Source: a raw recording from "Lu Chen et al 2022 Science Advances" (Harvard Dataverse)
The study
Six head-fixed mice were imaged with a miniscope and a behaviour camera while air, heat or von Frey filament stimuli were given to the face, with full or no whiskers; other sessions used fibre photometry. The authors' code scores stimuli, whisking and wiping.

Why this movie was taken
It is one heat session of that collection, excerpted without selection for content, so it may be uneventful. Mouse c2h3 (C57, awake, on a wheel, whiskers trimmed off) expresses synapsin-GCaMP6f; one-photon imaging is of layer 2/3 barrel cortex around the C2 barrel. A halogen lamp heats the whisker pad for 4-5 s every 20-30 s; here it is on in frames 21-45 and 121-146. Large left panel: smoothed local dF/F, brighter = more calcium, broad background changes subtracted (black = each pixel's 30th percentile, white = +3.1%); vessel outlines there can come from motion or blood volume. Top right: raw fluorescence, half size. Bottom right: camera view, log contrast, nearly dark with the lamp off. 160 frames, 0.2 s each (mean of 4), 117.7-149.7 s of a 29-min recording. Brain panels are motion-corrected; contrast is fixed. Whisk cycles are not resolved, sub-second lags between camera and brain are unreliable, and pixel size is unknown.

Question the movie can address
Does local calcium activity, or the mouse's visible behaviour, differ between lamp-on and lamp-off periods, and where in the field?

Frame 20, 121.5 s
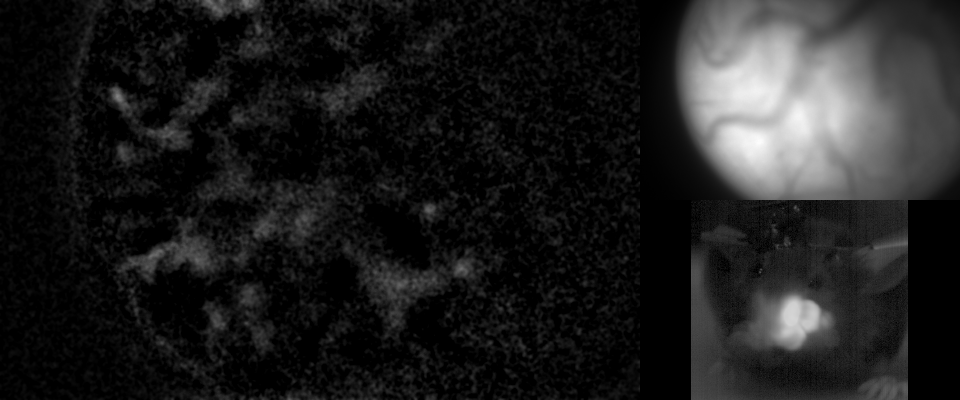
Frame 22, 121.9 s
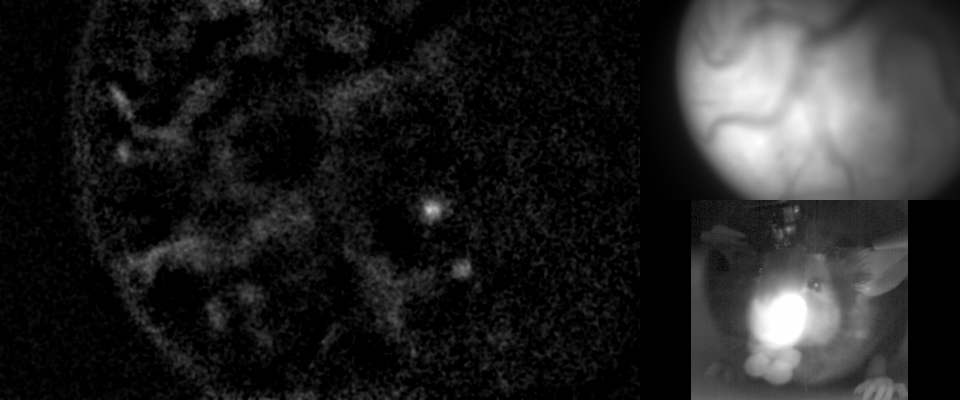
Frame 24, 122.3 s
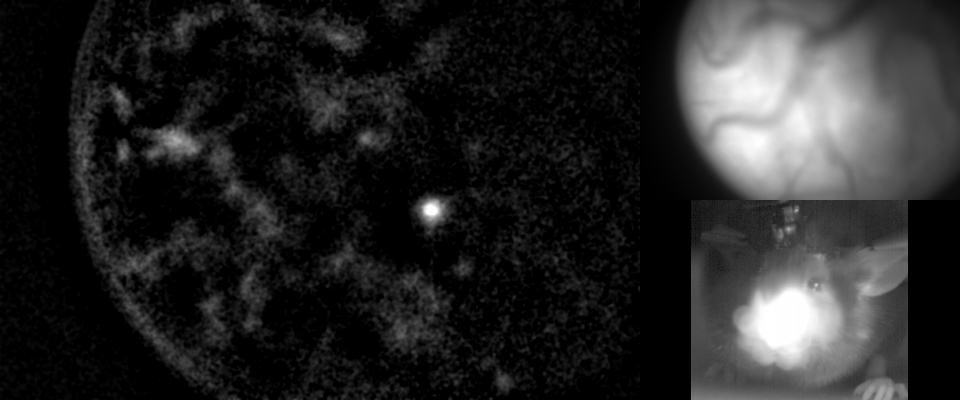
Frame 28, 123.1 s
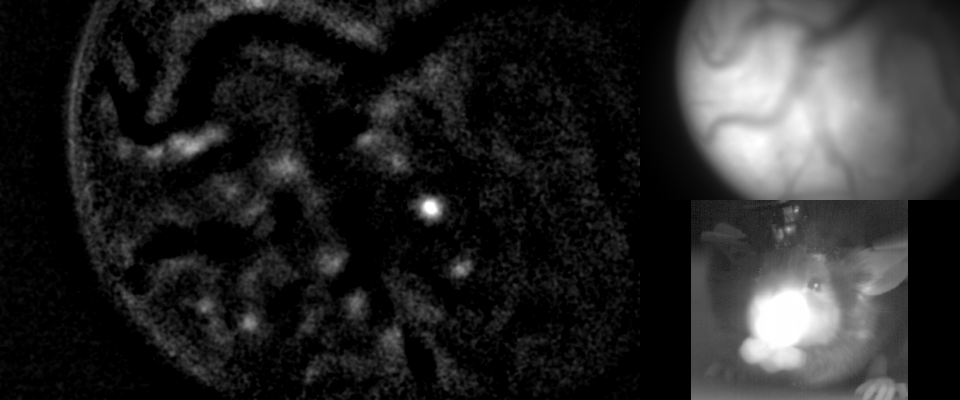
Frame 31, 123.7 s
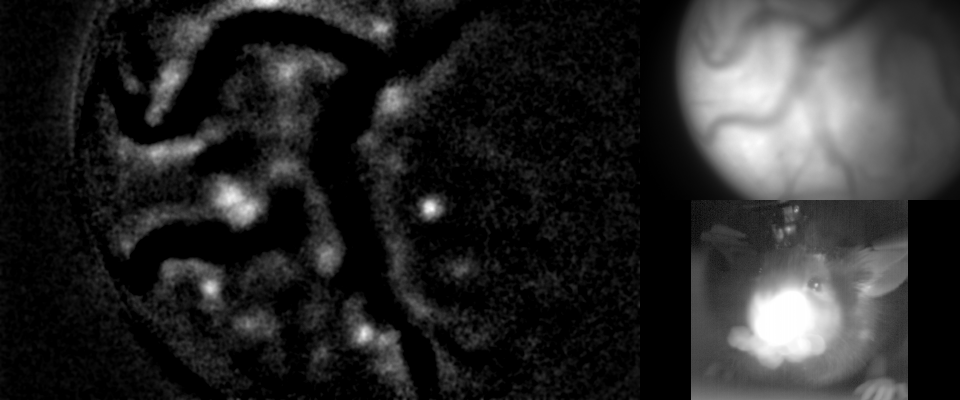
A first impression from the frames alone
Cortex, vessels and wiping may follow one slow cycle of about 15 s that the lamp happens to cross. Seen: quiet cortex with bright vessel bands (about 118.5-120.3 s) precedes the wiping bout at 121.5 s. The same state (about 132-135 s) precedes the dark bout at 136.2 s. Bright bands return at 144-149 s and the movie ends. The two bout onsets are about 15 s apart, and both follow seconds of stillness with falling compact activity. The second lamp comes on about 2 s after a bout ended, and no wipe follows. Inference: an infra-slow arousal and vasomotor cycle may gate both grooming and layer 2/3 recruitment, so the unequal trials could reflect the phase at which heat arrived. This account makes a testable prediction: another bout soon after the excerpt, near 151 s. Caution: one bout-to-bout interval cannot establish a period.

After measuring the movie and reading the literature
No 15-second cycle shown behind wiping bouts
The clip is too short to show that a 15-second inner rhythm decides when the mouse wipes its face; in the two mice that wiped, all five bouts were instead followed two to three seconds later by darker surface vessels, which probably reflects ordinary blood-flow changes after movement.

The tests that would decide the proposed 15-s cycle, many bout intervals and the predicted bout near 151 s, cannot be run: the excerpt holds one interval and ends at 149.7 s. What can be tested does not support it.

The sequence the reader saw is real. Mouse c2h3 wipes from frame 20 and again from about frames 90-93, and does not wipe in the second lamp. Before both bouts vessels are brighter than their median and compact sources few. But the same vessel state fills the last 7 s with no bout, the 14-s autocorrelation peak is what smooth noise often gives (p=0.10), and the first bout begins in the same 0.2-s frame as the first lamp light, so it is not clearly spontaneous. In c2h1, the one other mouse of the five movies opened that wipes repeatedly, intervals are 11.2 and 9.0 s, and a lamp 2.6 s after a bout still gives a wipe at the usual 4-s latency. Over five onsets in the two mice, pre-bout vessel brightness is unremarkable (p=0.22).

What is seen instead is vessels changing after movement. In 5 of 5 wiping onsets in 2 mice, raw vessel contrast is higher 2-3 s later (p=0.0003, window chosen after inspection). Three things limit this. After residual image shift is regressed out, 4 of 5 still rise (p=0.0055) but c2h3's lamp-free bout does not, and c2h3 alone is no longer significant. The two lamp-free bouts alone are not significant (p=0.12), so lamp and wiping are partly confounded. And vessels also darken in c2h5full and c2h4full without wiping, while the body moves, so the effect is not specific to wiping; c2h2 shows no relation.

Could processing have made it? Local dF/F subtraction can exaggerate the bands, but the change is also in the raw panel. Simulated shift or blur does not reproduce it; depth rises in 3 of 3 usable profiles and width in 2 of 3. Sub-pixel deformation is not excluded. The 4-frame averaging cannot create a change lasting seconds, but the 32-s excerpt can make one interval look like a period.

The cause is untested. A blood-volume rise after movement is my inference; with no reflectance channel it is not separated from neuropil calcium. It is the textbook expectation: movement drives much of spontaneous vascular fluctuation and is mistaken for vasomotion (PMC8802326), and dilation alters even inert GFP signal (PMC12119086). Nothing new in principle is left. The record does not mention it; the source paper was not available.

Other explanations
1. Infra-slow arousal/vasomotor cycle of about 15 s gating wiping and recruitment (about 5%). For: bright bands before 2 of 2 bouts in c2h3. Against: p=0.10; 9-11 s intervals in c2h1; over five onsets pre-bout vessel brightness averages the 61st percentile, p=0.22; 7 s of the same state without a bout. The decisive tests (full 29-min session; bout near 151 s) cannot be run: the excerpt ends at 149.7 s.
2. Lamp or arousal drives the vessels, independently of movement (about 10%). For: 3 of 5 bouts are in lamps, and lamp-free bouts alone are not significant. Against: of 11 lamp onsets without a wipe in the first seconds only 2 darken by 9% or more, both with body movement; the rest range from -5.0 to +3.9%.
3. Sub-pixel shift or tissue deformation (about 15% as the main cause, raised after). For: R2 0.50 and loss of bout 2's effect. Against: the 0.1-px shift simulation changes contrast by under 0.001, and depth rises in 3 of 3 profiles. The shift estimate may itself be pulled by vessel change (inference).
4. Separate question, why lamp 2 got no wipe: refractoriness (about 15%). Against, in another mouse: c2h1's bout ended at f108, lamp at f121, wipe at f142, the same 4-s latency as lamp 1.
5. Separate question, bout 1 evoked by lamp or its cue (about 60%) rather than spontaneous: same-frame onset, but too fast for heating, and the muzzle changes earlier.

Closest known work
Nearest: PMC8802326 (opened), review. Fidgets and body motion drive much of the spontaneous haemodynamic signal and 'vasomotion'; arteries dilate within seconds, veins over tens of seconds; grooming is a movement to detect. Same: movement then vascular change in awake somatosensory cortex. Differs: vessel diameter and intrinsic signals, mostly locomotion and whisking, no heat. Left as new here: only that five wiping bouts in one-photon GCaMP excerpts fit this, which is not a new principle.
PMC12119086 (opened): vessel dilation changes fluorescence of inert GFP in behaving mice. Differs: visual and cingulate cortex, no grooming.
PMC7556878 (opened): locomotion drives arterial dilation and pyramidal calcium. Differs: no grooming or heat.
PMC9243138 (opened): whisker-pad heat, weak barrel-field L2/3 multiunit response. Differs: nothing vascular or cyclic in the passages read.
PMC7758068 and PMC12361817 (abstracts only): sleep-state blood volume; vasomotion at 0.05-0.25 Hz in awake mouse.
PMC6800083 and PMC7886622 not available.

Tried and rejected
First vessel and non-vessel masks included the field edge or were empty (NaN); replaced by a ridge-filter mask. Raw camera difference is dominated by lamp transitions; replaced by a high-passed, saturation-masked measure with transitions interpolated. Spectrum not attempted: 32 s holds about two cycles. Profile D unusable. My first draft said all five bouts were robust; the shift-regression and lamp-free controls narrowed that. Searches on grooming-evoked cortical signals gave no direct match.

